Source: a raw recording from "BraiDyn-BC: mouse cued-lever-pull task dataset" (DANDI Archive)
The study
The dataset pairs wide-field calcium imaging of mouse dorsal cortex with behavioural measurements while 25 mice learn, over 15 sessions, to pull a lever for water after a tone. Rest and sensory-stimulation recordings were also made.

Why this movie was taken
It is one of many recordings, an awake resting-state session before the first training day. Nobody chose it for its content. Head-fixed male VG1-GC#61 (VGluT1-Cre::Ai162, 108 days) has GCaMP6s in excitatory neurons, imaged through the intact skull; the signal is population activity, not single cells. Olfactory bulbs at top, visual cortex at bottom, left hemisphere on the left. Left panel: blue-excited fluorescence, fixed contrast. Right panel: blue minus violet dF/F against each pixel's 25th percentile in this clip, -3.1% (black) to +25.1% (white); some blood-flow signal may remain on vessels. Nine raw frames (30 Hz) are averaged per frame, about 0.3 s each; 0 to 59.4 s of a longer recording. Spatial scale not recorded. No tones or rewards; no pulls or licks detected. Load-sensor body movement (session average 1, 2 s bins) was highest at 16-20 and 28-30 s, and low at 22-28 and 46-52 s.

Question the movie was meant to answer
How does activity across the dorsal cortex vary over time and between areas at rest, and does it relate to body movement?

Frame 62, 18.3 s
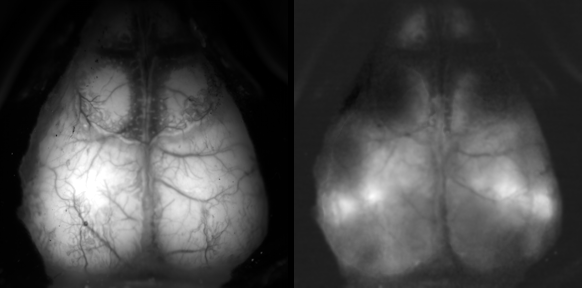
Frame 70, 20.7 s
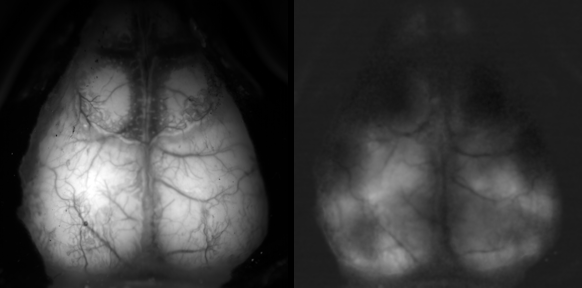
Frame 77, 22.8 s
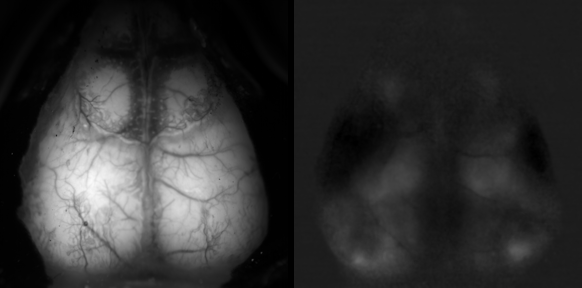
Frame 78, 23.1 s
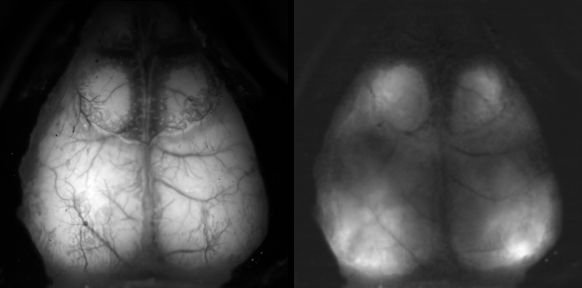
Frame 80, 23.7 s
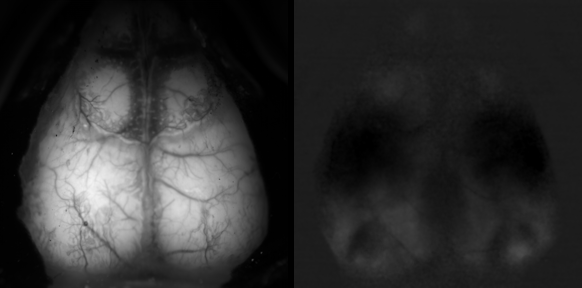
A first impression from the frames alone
Near single-frame front-and-back surge at 23.1 s superimposed on an anterolateral trough that is present before and after. Frames: at 22.8 s the anterolateral fields are dark, at 23.1 s almost the whole cortex is brighter with visual and frontal maxima, and at 23.7 s the dark ovals are back. Notes: nearly every area falls to about a tenth of its peak in 0.6 s, faster than GCaMP6s decay readily allows, in a low-movement bin and without the embossed vessel edges of 5.4 and 44.1 s. Inference: either a very brief synchronous excitatory volley plus a non-calcium component, a light or illumination transient, or an aberrant interictal-like discharge. Brief, large synchronous events are known from some transgenic lines with broad GCaMP6 expression, so this matters as a control for all rest data from this mouse.

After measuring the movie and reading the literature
A half-second flash across resting mouse cortex
In one resting mouse, visual and frontal cortex on both sides brightened together for about half a second, and brief widespread brightenings, with differing maps and an unsettled cause, also occurred in all five other recordings checked.

What cannot be tested comes first: there is no electrode, no eye or face video and no 30 Hz blue and violet frames, so the cause of this event is open.

What is seen is clear. At 23.1 s cortex brightens almost everywhere at once: visual cortex by about 14 points, frontal by about 9, somatosensory by about 1-2. The onset is mirror-symmetric (r=0.96). The next frame, not in the first reader's stills, is still bright. By 24.0-24.3 s left visual and anterolateral cortex are darker than before.

A lamp flicker is rejected: off-brain counts rise 0.4%, brain 5.2%, and blue alone shows the event. A real shift of about 0.1 pixel accompanies it but predicts only about 0.7% change. Averaging nine frames blurs timing; it could not make this pattern.

Brief widespread events are present in 5 of 5 other movies, 30 events in 3 mice with this one. Only 15 of 30 share the front-and-back pattern, 11 of them in GC51. Brevity was part of the selection, and no movie lacks such events.

Several measurements go against a simple quiet-waking account. Low-movement bins hold 22 of 30 events, about 18 expected. Dips below the earlier level follow 21 of 29, again about 18 expected. Small image shifts occur at 21 of 30. I therefore no longer claim that such events belong to quiet waking or end in a characteristic pause, and I give a twitch, startle or eye movement more weight.

The first reader's point about decay partly stands. The fall to 0.20 at 0.6 s is matched in other movies (27 of 72 onset-selected jumps at or below 0.25), but frame 78 is the only one of six in this clip. It is faster than a half-decay near 0.5 s from a steady baseline; reduced firing afterwards could explain that but is inferred.

The nearest paper opened is Steinmetz 2017: brief flashes in GCaMP6 mice, mostly anterolateral, with LFP support. Frame 78 is visual-dominated and solitary. GC51 and GC127 at rest, with 15 and 10 events, are closer in rate and width. The source paper says no aberrant activity was seen, citing Fig. S2, which I could not view; averaged one-minute excerpts cannot overturn it.

I commit to a real brief synchronous volley (95%): ordinary and not movement-triggered 45%, tied to a small movement 28%, aberrant 22%, artefact 5%.

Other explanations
1) Volley tied to a small twitch, startle, blink or eye movement: about 28%, raised after a check. For: shift >=0.06 px at 21 of 30 events, movie medians at events 0.07-0.18 px versus 0.00-0.04 px overall; frame 78 itself shifts. Against: low load bin (2 s resolution); 9 of 30 events without such a shift; the no-motion control was run only for frame 78, so activity texture could bias shifts elsewhere.
2) Aberrant interictal-like discharge: about 22%. For: in GC51, 972 of 1243 block peaks >10% are 0.4-0.8 s wide, in GC127 rest 825 of 1463 (blocks are not independent); 15 and 10 events in 59.4 s lie within Steinmetz's 0.1-0.5 Hz; frontal is the largest region in 13 of 30 events, 7 of them in GC127 rest. Against: one event in this clip, with intermediate widths beside it (0.64, 0.70, 1.15 s); visual is largest in 16 of 30 including this one; GC51 onset maps vary (r -0.49 to 0.91); the authors report none.
3) Light, correction or motion artefact as main cause: about 5%. Against: off-brain and motion tests above; violet proxy steady in block mean (-0.7 to -0.5), though in left visual cortex the proxy moves about -2 points, which adds to the corrected amplitude.

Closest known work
Nearest: PMC5604087 (opened, Steinmetz 2017). Same: brief, large, bilateral wide-field flashes in GCaMP6 mice, found by width against prominence; includes one GCaMP6s Ai94 mouse and 1 of 5 Slc17a7;Camk2a-tTA;Ai93 mice. Differs: LFP support, mainly anterolateral and weak in visual cortex, Ai162 not in its incidence table. Left as new: only that brief widespread events, half of them front-and-back, are counted in 3 Ai162 mice; their cause is open.
PMC5550430 (passages opened): drug-induced interictal events, median 0.5 s, V1 focus, LFP quiescence afterwards.
PMC6331430 (passages opened): large slow fluctuations in quiet waking, mostly membrane potential.
PMC12307678 (passages opened): same dataset, denies aberrant events.
PMC11603655 (passages opened): resting calcium events; no matching flash found.
PMC5444901, PMC7259746 (search openings only): active and silent states.

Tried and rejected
Rejected: light transient; motion as sole cause; identical repeated frames.
Withdrawn after a check: that a pause after the event is characteristic (21/29, chance about 18), that events favour quiet bins (22/30, chance about 18), and that the fall needs no special account.
Wrong or uninformative: first mirror test used a wrong midline (redone in 31); edge energy is raised by activity texture (frame 78 3.98, frame 19 4.22).
Not runnable: LFP, video, raw 30 Hz blue/violet, whole-session counts.
Averaging and excerpting: nine-frame averaging can lower and widen a fast event and hides area order, but cannot create a bilateral regional one. The 25th-percentile baseline is set per clip, the display floor truncates the trough (about 10% of right-panel pixels black in frame 81), and 60 s of 10 minutes cannot give rates. Brief events were selected by width, so their short duration is partly built in.

